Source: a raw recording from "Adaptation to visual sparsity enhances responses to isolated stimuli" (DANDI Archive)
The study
The authors image genetically targeted neurons of the motion-vision pathways in the optic lobe of living, head-fixed Drosophila viewing light and dark patterns. They ask whether and how these neurons adapt to stimulus sparsity, that is, whether contrast changes are rare and isolated or dense.

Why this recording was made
It is one of many covering several cell types. Here L5 lamina neurons (ON pathway) of a female, 2-7 days old, express the calcium sensor GCaMP6f (brighter = more calcium; split-GAL4 R21A05AD/R31H09DBD). One two-photon plane. Top panel: fluorescence. Bottom panel: change from each pixel's median in this clip (grey none, white brighter, black dimmer). First 59.69 s of about 15 min; 195 frames, each averaging 4 raw frames, about 0.31 s per frame at the stated 13 frames/s (the file also carries a conflicting rate of 3). Scale, stimuli and stimulus times are not recorded. Background was subtracted and images smoothed; alignment jumps were undone in 17 raw frames, and remaining whole-image jumps are not neural activity. Speckle is photon noise; paired black and white edges may be tissue motion; faint stripes may be stray stimulus light. No bleaching correction. The clip was not chosen for its content and may be uneventful.

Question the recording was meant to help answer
Does calcium in L5 neurons change during visual stimulation, and if so when, where along the labelled tissue, and in which direction?

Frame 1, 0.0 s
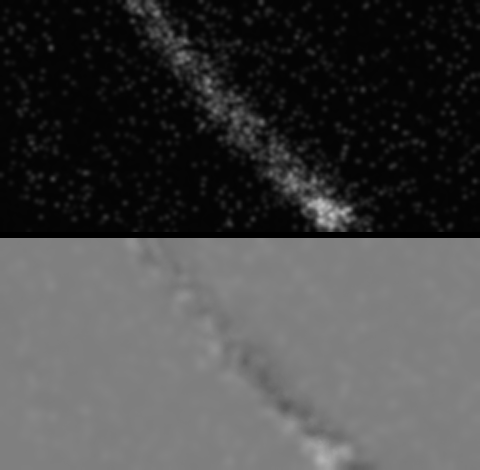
The L5 neurons are lamina cells, roughly one per visual column, that send an axon into the medulla and, from other work, arborize in its outer layers (M1/M2) and in M5. They get little direct photoreceptor input. L1, which hyperpolarizes to light, connects strongly to L5 and releases glutamate, probably inhibitory here, so brightening should relieve L5 and let it depolarize. Calcium would then enter its processes and terminals, where it drives transmitter release onto ON-pathway partners, and GCaMP6f would brighten within a fraction of a second. The experiment asks whether that response is rescaled when contrast changes are rare or dense.

Here the labelled processes form one continuous oblique band, probably neighbouring columns' arbors merged within a single medulla layer, although the layer cannot be identified and single cells are not resolved. Most of the band is dim, consistent with modest resting calcium, while arbors at one end are brighter, through more calcium, more indicator or better focus. That end also exceeds its clip median, but the rest of the band is darker along one flank and slightly brighter along the other, as a sideways tissue shift would produce. So this frame gives a baseline, not evidence of a visual response.

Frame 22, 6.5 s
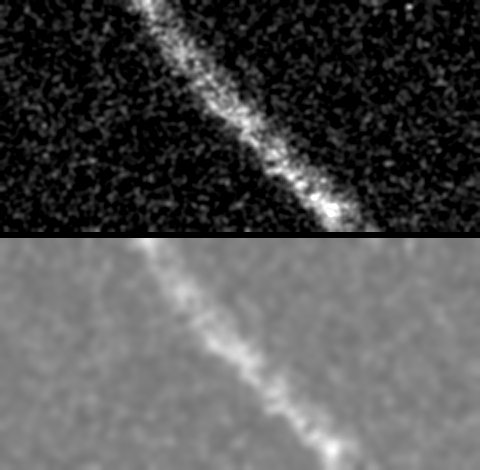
The L5 arbors gain calcium along the whole band in two brief episodes, as a field-wide brightening would produce. The band is dim at first, brightens along its length at 4.3 s, is already fading by 4.9 s, falls back by 5.5 s and is bright again now. Each time the unlabelled tissue also becomes noisier, probably because stray light from a bright screen reaches the detector. That would fit ON drive: L1 hyperpolarizes, its inhibition lifts and L5 depolarizes. Leaked light should add equally to labelled and unlabelled tissue, but after background subtraction the unlabelled tissue rises by less than a tenth as much as the arbors, so leakage can explain only a small part. The noise is also up at 4.0 and 6.2 s, one frame before the arbors are strongly bright, as expected if calcium must first enter, although the band is displaced sideways at 6.2 s.

The arbors at the bright end behave partly independently. They stay above their median from 0.3 to 4.0 s, before any noisier background, then sink slightly below it by 5.8 s. Local calcium could do this, probably in a few columns, although tissue or focus shifts remain possible.

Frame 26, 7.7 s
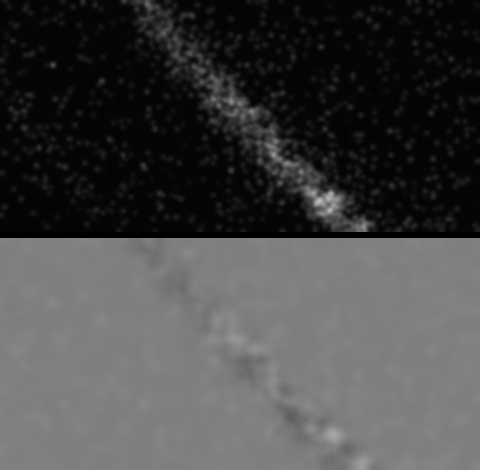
The L5 arbors are probably returning to resting calcium after a field-wide bright period ends, which strengthens the case that at least part of the rise was calcium. The whole band stays above its median through 7.1 s. By 7.4 s the surrounding noise has dropped sharply, yet much of the band remains modestly elevated, and only by 7.7 s does it sit near or slightly below its median. Stray light or a change in detection should end together with the noise, whereas GCaMP6f, in other neurons, takes a few tenths of a second to dim as calcium is pumped out and buffered. If the noise marks light, its loss would depolarize L1, renewing inhibition of L5 and closing calcium entry.

The lag is only one frame and patchy, so a focus shift could still contribute. The arbors at the bright end keep some excess at 7.7 s, but the dark patches beside it suggest tissue movement there.

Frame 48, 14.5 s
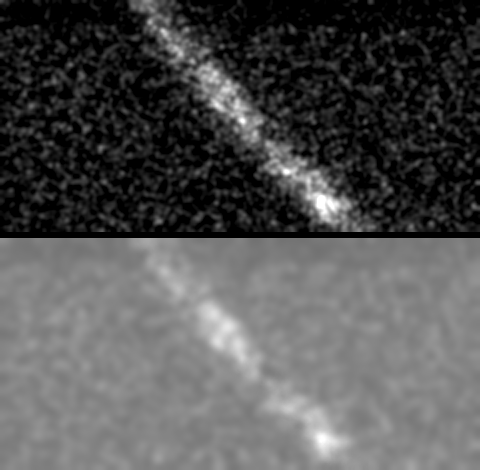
The L5 arbors cycle between low and high calcium with the field-wide light, and the cycle is regular: noise in the surrounding tissue returns at about 8.0, 10.2, 12.3 and 14.2 s, roughly every 2 s, and a rise along the whole band follows each time. Fluorescence is up at 8.3–8.9 s, below the median along most of the band at 9.8 s when the noise is low, and up again at 10.5 and 12.6 s. Such a clockwork rhythm is what repeated light flashes would give. L1 inhibition would be lifting in each bright phase and returning in each dim one.

The arbors lag the light. At 10.2 and 14.2 s the background is already noisy, yet most of the band is still near or below its median; one frame later it is strongly elevated. Leaked light or a change in detection would act at once, whereas calcium entry and GCaMP6f need a few tenths of a second. Within each episode the gain is largest in its first fully lit frame and shrinks while the noise persists.

The gain is uneven: by 13.2 s the middle arbors exceed their median more than the bright end does, and by 14.5 s both are strongly elevated with a weaker stretch between. Some columns probably gained more calcium, though tissue or focus shifts could contribute. Without stimulus times, the link to light remains inferred.

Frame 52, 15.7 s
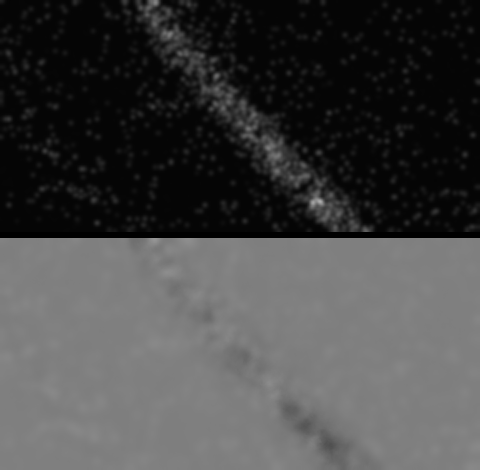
The L5 arbors are losing calcium again, and the fall starts while the presumed light is still on. Most of the band dims from 14.5 to 14.8 s although the surrounding noise is unchanged, and the bright end loses most by 15.1 s while the upper arbors hold their gain. As every earlier episode faded in the same way, L5 drive probably sags during sustained light, through L1 decay or feedback inhibition, although dimming stimulus light or a focus shift could still contribute.

When the noise drops sharply at 15.4 s, the upper and middle arbors still exceed their median, and only at 15.7 s does most of the band reach or fall below it. This repeats the one-frame lag seen near 7.4 s, as expected if calcium clears and GCaMP6f dims after L1 inhibition returns. The arbors at the bright end go from a strong excess to the deepest deficit, so their calcium probably swings most, though paired flanks there at 15.4 s suggest some movement. The median includes bright periods, so this deficit need not mean calcium below rest.

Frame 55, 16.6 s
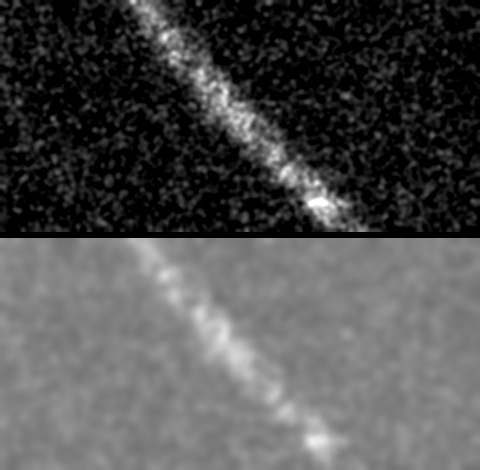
The L5 arbors finish losing calcium and then regain it, and the order of events again favours real ON-type drive at light onset. With noise in the surrounding tissue still low, the deficit becomes more continuous along most of the band at 16.0 s, as expected if calcium is still being cleared. At 16.3 s the noise jumps across the field and fills the whole frame, but the arbors exceed their median only modestly and patchily. By 16.6 s their gain has roughly doubled along the band, although the noise is no stronger.

Leaked light would add its full share at once, whereas calcium entering after L1 inhibition lifts, reported by GCaMP6f, would build over a few tenths of a second. This repeats the onset lag at 10.2 and 14.2 s and complements the lag at light offset. The arbors at the bright end again swing from deepest deficit to one of the strongest gains. The band also shifts slightly sideways at 16.6 s, but a movement that happened to follow each light onset in the same way is an unlikely cause of the late rise.

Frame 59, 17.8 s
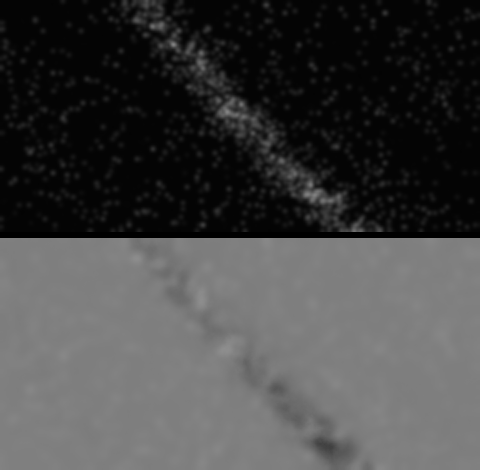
The L5 arbors pass through another rise and fall of calcium, and the fall again begins before the presumed light ends. Their excess over the median peaks at 16.6 s and shrinks at 16.9 and 17.2 s, although noise persists in the surrounding tissue. L5 drive may therefore be transient, strongest soon after L1 inhibition lifts and then sagging. The noise is somewhat weaker by 17.2 s, however, so fading light or loss of focus could contribute.

The middle arbors hold their gain longest, while those at the bright end are already only patchily elevated at 17.2 s. When the noise collapses at 17.5 s, only scattered middle arbors remain slightly above median and the bright end is below it; by 17.8 s the deficit has spread and deepened there. Continued dimming after the noise drops fits calcium clearance once inhibition returns, but this offset tail is weaker than those near 7.4 and 15.4 s, and small sideways shifts could mimic part of it.

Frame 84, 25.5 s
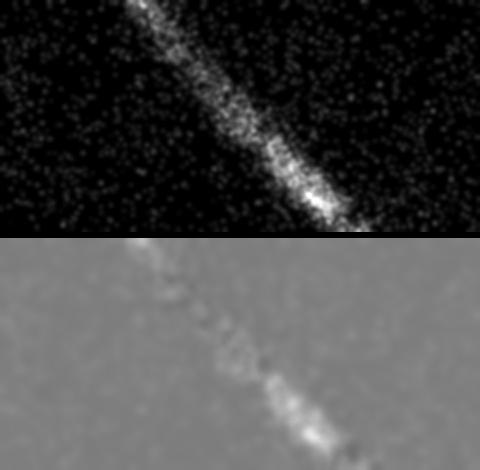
The L5 arbors hold a prolonged low-calcium phase, then those toward the bright end gain calcium locally. In the sampled frames from 19.1 to 23.1 s, background noise stays low and most of the band sits below its median, as expected if L1 inhibition persists in darkness. Only a weak, patchy excess appears near the bright end at 21.5 s, and it is gone by 23.1 s.

By 24.3 s a compact group of arbors there is brilliant, while the unlabelled tissue stays quiet and the upper band changes little. Leaked light cannot explain that, nor can a sideways shift, since no matching dark flank appears; a focus shift could still contribute. Probably a few columns were driven by a local bright feature, or were spontaneously active, so field-wide light is not the only possible driver.

At 25.5 s the noise has risen, but the upper and middle arbors gain only modestly. The bright-end group remains elevated over a longer stretch, its peak reduced, so calcium there is sustained or renewed.

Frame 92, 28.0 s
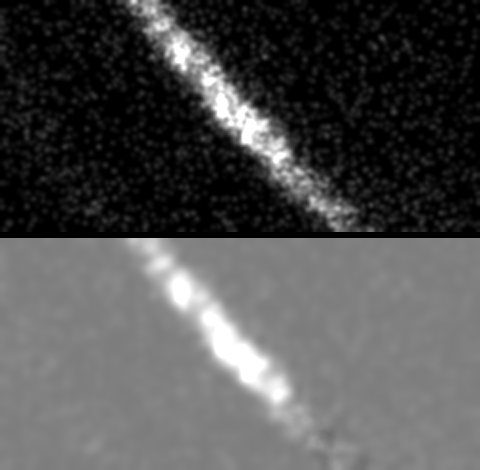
The L5 arbors now gain calcium column by column along the band, so the drive is local and probably follows a bright feature crossing the eye. The bright-end group first loses its calcium, fading from 25.5 to 26.5 s and falling below its median by 26.8–27.1 s. By 27.7 s the upper arbors are brilliant while the bright end is still in deficit; by 28.0 s the strongest gain has spread into the middle arbors, the uppermost have begun to dim, and the bright end has only returned to about its median.

Neither leaked light nor a field-wide change in detection would give this opposite, shifting pattern, and no matching dark flank suggests sideways movement; a tilting focus could contribute. Because medulla columns map neighbouring points in visual space, L1 inhibition was probably lifted in successive columns. The faint parallel strip beside the band at 27.7 s may be another L5 arbor layer, or stray light.

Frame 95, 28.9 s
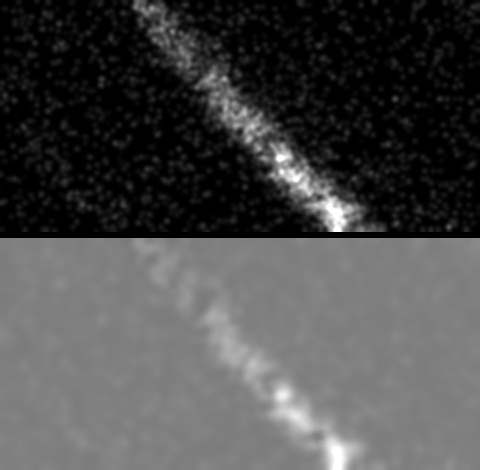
The L5 arbors complete the sequence begun at the upper end: calcium falls there and in the middle while it rises in the columns toward the bright end. The strongest excess has moved into the lower-middle arbors by 28.3 s, although at lower amplitude. By 28.6 s the bright-end group has joined as a separate spot, and at 28.9 s it dominates while the uppermost arbors are near their median. This supports a bright feature releasing neighbouring columns from L1 inhibition in turn, crossing the labelled stretch in about 1.2 s.

The arbors left behind dim over several frames, as expected from calcium clearance and GCaMP6f decay. That fits a passing bar, or a transient response to an edge. Background noise changes little, so leaked light is an unlikely cause. The weak gap before the bright end means the spread is not perfectly smooth, and the broken band outline at 28.9 s shows that tissue movement adds some of the patchiness.

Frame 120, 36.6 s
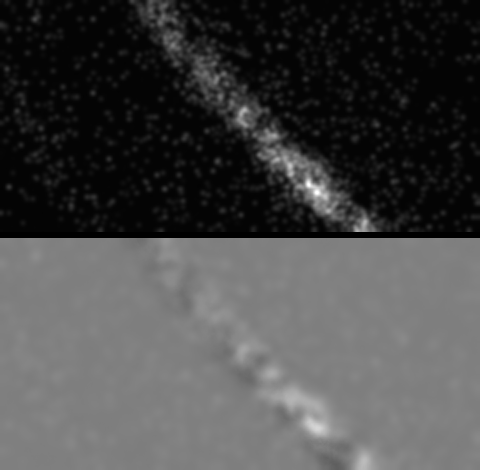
The L5 arbors lose the calcium left by the passing wave, stay low for several seconds, then partly regain it. By 30.2 s the whole band is back near its median while background noise is still present, so calcium had largely cleared before the presumed light ended, as a transient response would. With noise low from 31.4 to 35.4 s, most arbors sit below median and those toward the bright end go deepest, consistent with renewed L1 inhibition in darkness.

At 32.6 s one small group near the bright end brightens alone. The driver could be a local feature or spontaneous activity, but a bright process moving into focus is also possible.

By 36.6 s the lower-middle arbors are clearly brighter and the upper ones modestly so, with only a little more background noise. A dark flank along one side shows that the band has shifted sideways, yet the raw fluorescence has also risen, so movement alone is unlikely. The strongest gain lies about where the 32.6 s spot was: either the same columns were driven again or similar tissue shifts exposed the same processes.

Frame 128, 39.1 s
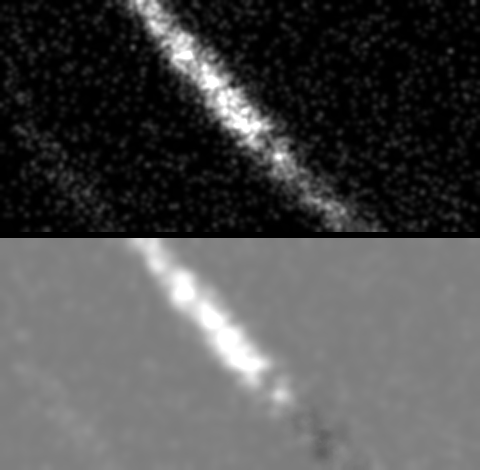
The L5 arbors show two local calcium episodes, the second much stronger and in different columns. The gain in the lower-middle arbors shifts toward the bright end by 37.5 s, then fades through 38.2 s, as expected if a brief release from L1 inhibition ends and calcium clears. By 38.8 s the middle arbors are brilliant while the bright end has fallen below its median. At 39.1 s the excess also includes the uppermost arbors, which were near or below median one frame earlier.

Background noise changes little from 37.5 s, so leaked light cannot explain these opposite changes. The later spread runs toward the upper end, opposite to the 27.7–28.9 s wave, so a bright feature probably crossed these columns in the reverse direction or expanded. A focus tilt could contribute, although broad paired dark flanks are absent.

The faint parallel strip returns at 39.1 s, again with strong upper arbors, which makes a second L5 arbor layer likelier than stray light.

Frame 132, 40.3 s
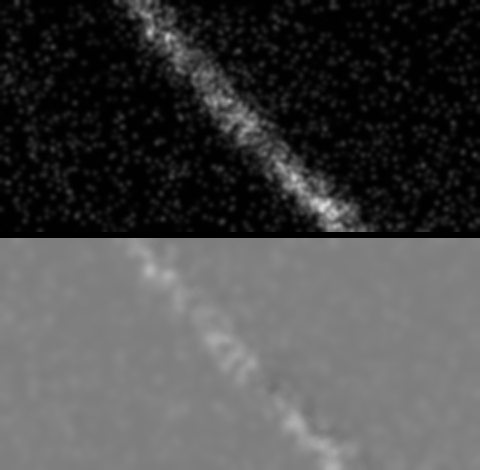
The L5 arbors are clearing the calcium from the strong local episode, and its spread toward the upper end finishes first. The middle arbors already dim between 39.1 and 39.4 s while the uppermost stay strongly elevated, then both fade through 39.7 and 40.0 s to a patchy, modest excess at 40.3 s. Noise in the unlabelled tissue drops only slightly and is still well above its dark level, so lost stray light cannot explain the decline. A fall over about a second fits drive that has ended or weakened, followed by calcium clearance and GCaMP6f decay, as in a transient ON response, although L1 inhibition is not observed.

The arbors toward the extreme bright end instead climb over several frames from a deficit at 39.1 s to modestly above their median, which probably marks the start of calcium entry there as the upper columns finish. The dark flank beside them shows that a sideways shift contributes to the contrast.

The faint parallel strip fades along with the upper arbors, further favouring a second L5 layer, though shared focus changes remain possible.

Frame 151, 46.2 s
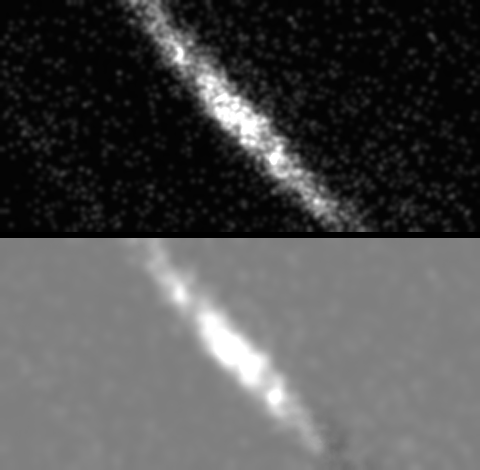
The L5 arbors go through a local calcium rise, a low phase lasting about three seconds, then a stronger local rise in different columns. The lower-middle and bright-end arbors gain strongly from 40.6 s, peak at 40.9 s and are already fading at 41.2 s, with little added noise in the unlabelled tissue. The drive has thus moved on to these columns from the upper ones.

The whole band is near its median by 42.2 s while some noise remains, then below it from 42.8 to 45.5 s as the noise becomes low. The deficit is deepest toward the bright end, as expected if calcium clears and L1 inhibition returns in darkness.

At 45.8 s the middle arbors brighten abruptly while the bright end is still in its dark-phase deficit and the uppermost arbors gain less. By 46.2 s the middle is brilliant, the lower-middle has joined and the upper arbors are clearly elevated, yet the extreme bright end is only at about its median. Noise has returned, but leaked light would not spare one end. Probably a bright feature reached the middle columns first, as at 38.8 s; focus or a sideways shift may add to the contrast.

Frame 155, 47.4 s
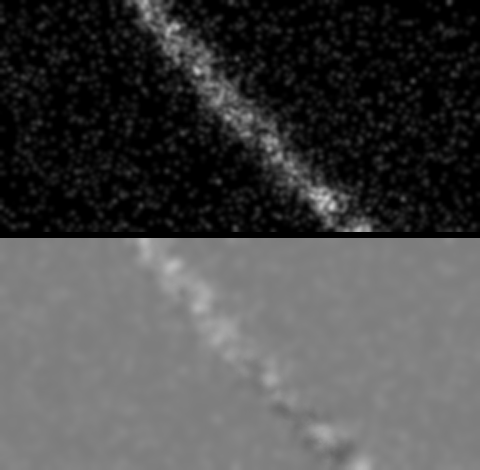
The L5 arbors pass a calcium rise from the middle columns to the uppermost ones and then clear it, so the episode at 46.2 s was travelling. The middle arbors stay brilliant through 46.5 s as the upper ones strengthen. By 46.8 s the strongest excess sits at the uppermost arbors while the middle is already dimming, and by 47.4 s only a patchy, modest gain remains. Noise in the unlabelled tissue does not fall, so lost stray light cannot explain the decline. Drive was probably brief in each column, with GCaMP6f dimming as calcium cleared.

This closely repeats the order seen from 38.8 to 40.3 s, making spontaneous activity less likely and a repeated moving bright feature more likely, though tilting focus could mimic some of it. The faint parallel strip is again visible around 46.5–46.8 s, consistent with a second L5 layer.

The arbors at the bright end rise from deficit to patchy excess, but dark flanks show that movement contributes.

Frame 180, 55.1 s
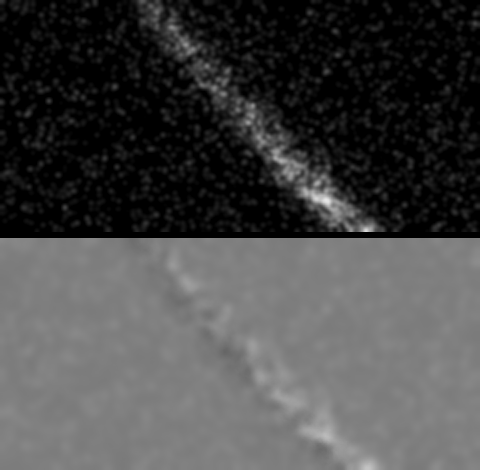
The L5 arbors toward the bright end take up the calcium rise as the upper columns finish theirs, then the whole band clears, and the same end is driven again. The lower-middle and bright-end arbors climb at 47.7 s, peak at about 48.0 s and are still clearly elevated at 48.6 s, while the upper ones sit near or below median. Such opposite changes cannot come from leaked light. The same order occurred between 39.1 and 40.9 s, so a repeated moving feature becomes likelier than chance activity.

By 49.8 s most arbors have fallen below median, and the deficit deepens by 51.1 s as background noise becomes low. It persists at 52.6 s, greatest toward the bright end, consistent with calcium clearance and renewed L1 inhibition.

From 52.9 s noise returns, and by 53.5–53.8 s the lower-middle to bright-end arbors gain strongly, while the upper ones barely change. This gain shrinks to about a third by 55.1 s although the noise is if anything stronger, again suggesting a transient response. However, the dark flank along the upper and middle band shows a sideways shift, so the modest excess there is not secure evidence of calcium entry.

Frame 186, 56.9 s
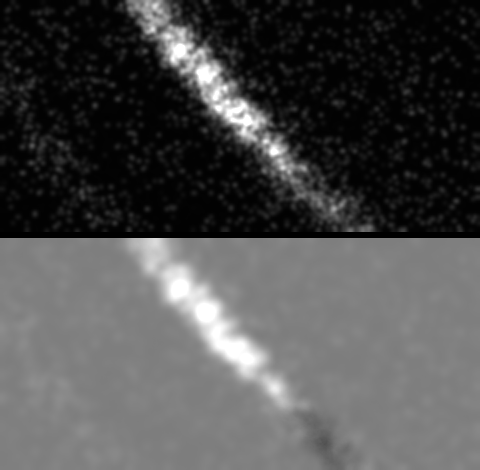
The L5 arbors first clear calcium, then a new rise sweeps from the upper columns toward the bright end, in the same order as the 27.7–28.9 s wave. The earlier gain fades by 55.7 s, and by 56.0–56.3 s the lower-middle and bright-end arbors are below their median although noise in the surrounding tissue persists. The fall thus does not need the presumed light to end.

The uppermost arbors show a slight excess at 56.3 s and are brilliant by 56.6 s. By 56.9 s the peak has moved into the middle columns and the uppermost are dimming, while the bright end remains in deficit. Leaked light cannot explain this, and no paired dark flank suggests a sideways shift. A bright feature probably lifted L1 inhibition column by column, with fast calcium entry at its leading edge and clearance behind, though tilting focus is not excluded.

The faint parallel strip reappears with this rise and extends further along its length by 56.9 s, consistent with the same columns' arbors in a second layer.

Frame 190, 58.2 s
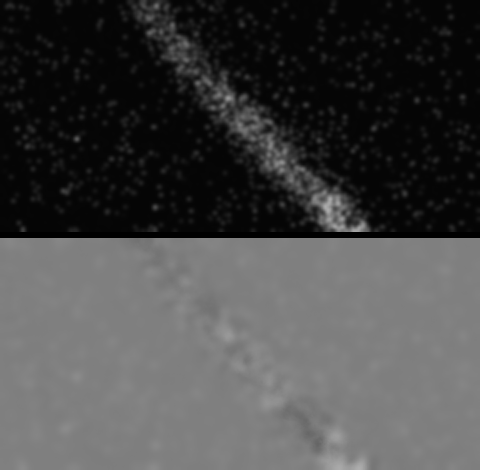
The L5 arbors carry the calcium rise a little further toward the bright end, then mostly clear it in place. By 57.2 s the peak has moved from the upper-middle into the middle and lower-middle columns, with the uppermost already dimming. At 57.5 s the excess is about half as large and no longer advancing clearly, and by 58.2 s most arbors are near their median. Noise in the surrounding tissue wanes over the same second and is close to its dark level by 58.2 s, so the presumed light was ending as calcium fell. The drive may therefore have stopped because the bright feature left, leaving calcium clearance and GCaMP6f decay to shape the decline. The lost stray light itself is far too small to account for it.

The bright-end arbors stay in deficit through 57.5 s, then show a small excess at their extreme end. This could be late calcium entry, but the adjacent dark flank makes movement a contributor. The match to the 27.7–28.9 s wave is thus only partial: that one reached this end strongly, whereas this one has not.

The faint parallel strip fades along with the main band, consistent with the same columns' second layer.

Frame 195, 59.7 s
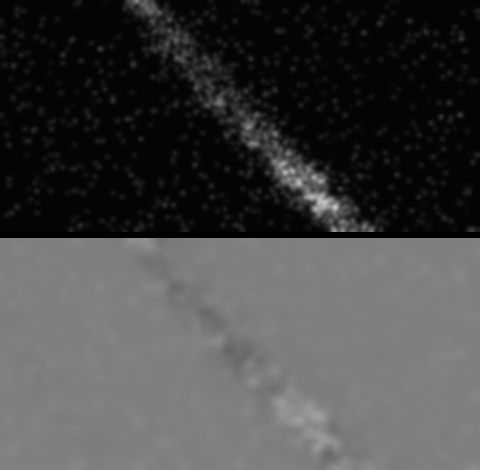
The L5 arbors at the extreme bright end finish a small, brief calcium rise, the rest of the band clears, and then lower-middle columns show the start of another. The end group peaks at 58.5 s as a compact spot and fades by 59.1 s. The small excess at 58.2 s was thus perhaps real calcium entry, but it is far weaker and narrower than when the 27.7–28.9 s wave reached this end, so the match remains partial and movement could produce much of it.

By 58.8–59.1 s most arbors are below median and noise in the surrounding tissue is at its dark level, so this is the same low phase that followed the earlier light episodes, with L1 inhibition presumably renewed. A faint lower-middle spot appears at 59.4 s, and by 59.7 s a modest gain extends toward the bright end while the middle and upper arbors stay low. Leaked light cannot explain this, as the background stays quiet. It resembles the small local rises in quiet periods near 21.5 and 32.6 s, so spontaneous activity, a dim local feature, movement or focus are all possible. The clip ends before its course is clear.

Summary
L5 lamina neurons, about one per visual column, carry ON signals into the medulla. In other work, L1 releases more glutamate at light OFF than ON, and ON responses need glutamatergic and GABAergic inhibition spread over several synapses [PMC6845231]. Brightening should therefore relieve L5, depolarize it and admit calcium. L1 and voltage were not observed here.

The labelled arbors began mostly dim. From 4 to 17.5 s calcium rose and fell along the whole band seven times, about every 2 s, each time just after noise marking screen light appeared. The peaks stayed nearly constant across the seven. A low phase followed until about 23.5 s.

Then came four epochs of local activity (about 23.7–29.5, 36.6–42, 45.8–49.5 and 52.9–58 s), separated by low phases of a few seconds. In the first and last, a rise toward the bright end came first, then a stronger one travelled from the upper columns downward (27.4–29.2 s strongly to the bright end, 56.3–57.5 s mostly to the lower-middle). In the second and third, the strong rise ran from the middle to the uppermost columns (38.8–39.4, 45.8–46.8 s), and the bright end rose after it (40.9, 48.0 s). Moving bright features probably drove neighbouring columns in turn.

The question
Largely answered: yes, calcium in L5 arbors changes, mainly as increases followed by returns to a dark-phase level. When: one frame (0.2–0.3 s) after each field-wide light, and again during the local epochs. Where: the whole band during field-wide light, then single groups of columns in sequence (27.7, 28.9, 38.8, 46.8, 56.6 s). The unlabelled tissue gained only a small fraction as much as the arbors, so leaked light explains little; movement adds patchiness. Recordings of other flies in the same dataset show the same seven light episodes, and L5 and Mi1 cells rise just after each, whereas L3 cells rise when the light ends. All three also respond near 27, 39, 47 and 57 s. A shared stimulus and ON polarity are therefore strongly supported, although the stimulus itself was not recorded. Adaptation to sparsity cannot be judged from this clip.

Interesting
1. L5 calcium falls while the light persists: averaged over the seven episodes, about a quarter of the peak is lost within one frame of unchanged light noise (for example 16.6–16.9 s). L5 drive is probably transient, through L1 decay or feedback inhibition. Confidence is moderate. Timed light steps of several durations, with L1 and L5 imaged together, would test this.

2. Local features drove the middle arbors about twice as strongly (28.0, 39.1, 46.2, 57.2 s) as field-wide light did. Wide-field light may recruit surround inhibition, or the features may be brighter or better placed. The bright end, while other columns are active (45.8, 56.6 s), sits only at its own dark-phase level, so it shows no suppression below that. Confidence is low. Spots and annuli of matched contrast would separate these.

3. A faint parallel strip brightens with the upper arbors (27.7, 39.1, 46.8, 56.9 s), not with the bright end, and lies directly across from those upper arbors, perpendicular to the band, as the columns should run. It is probably the same columns' arbors in a second medulla layer; L5 and L1 are reported to connect in both M1 and M5 [PMC7485980]. Confidence is moderate to high. Sparse single-cell labelling and volumetric imaging would test this.

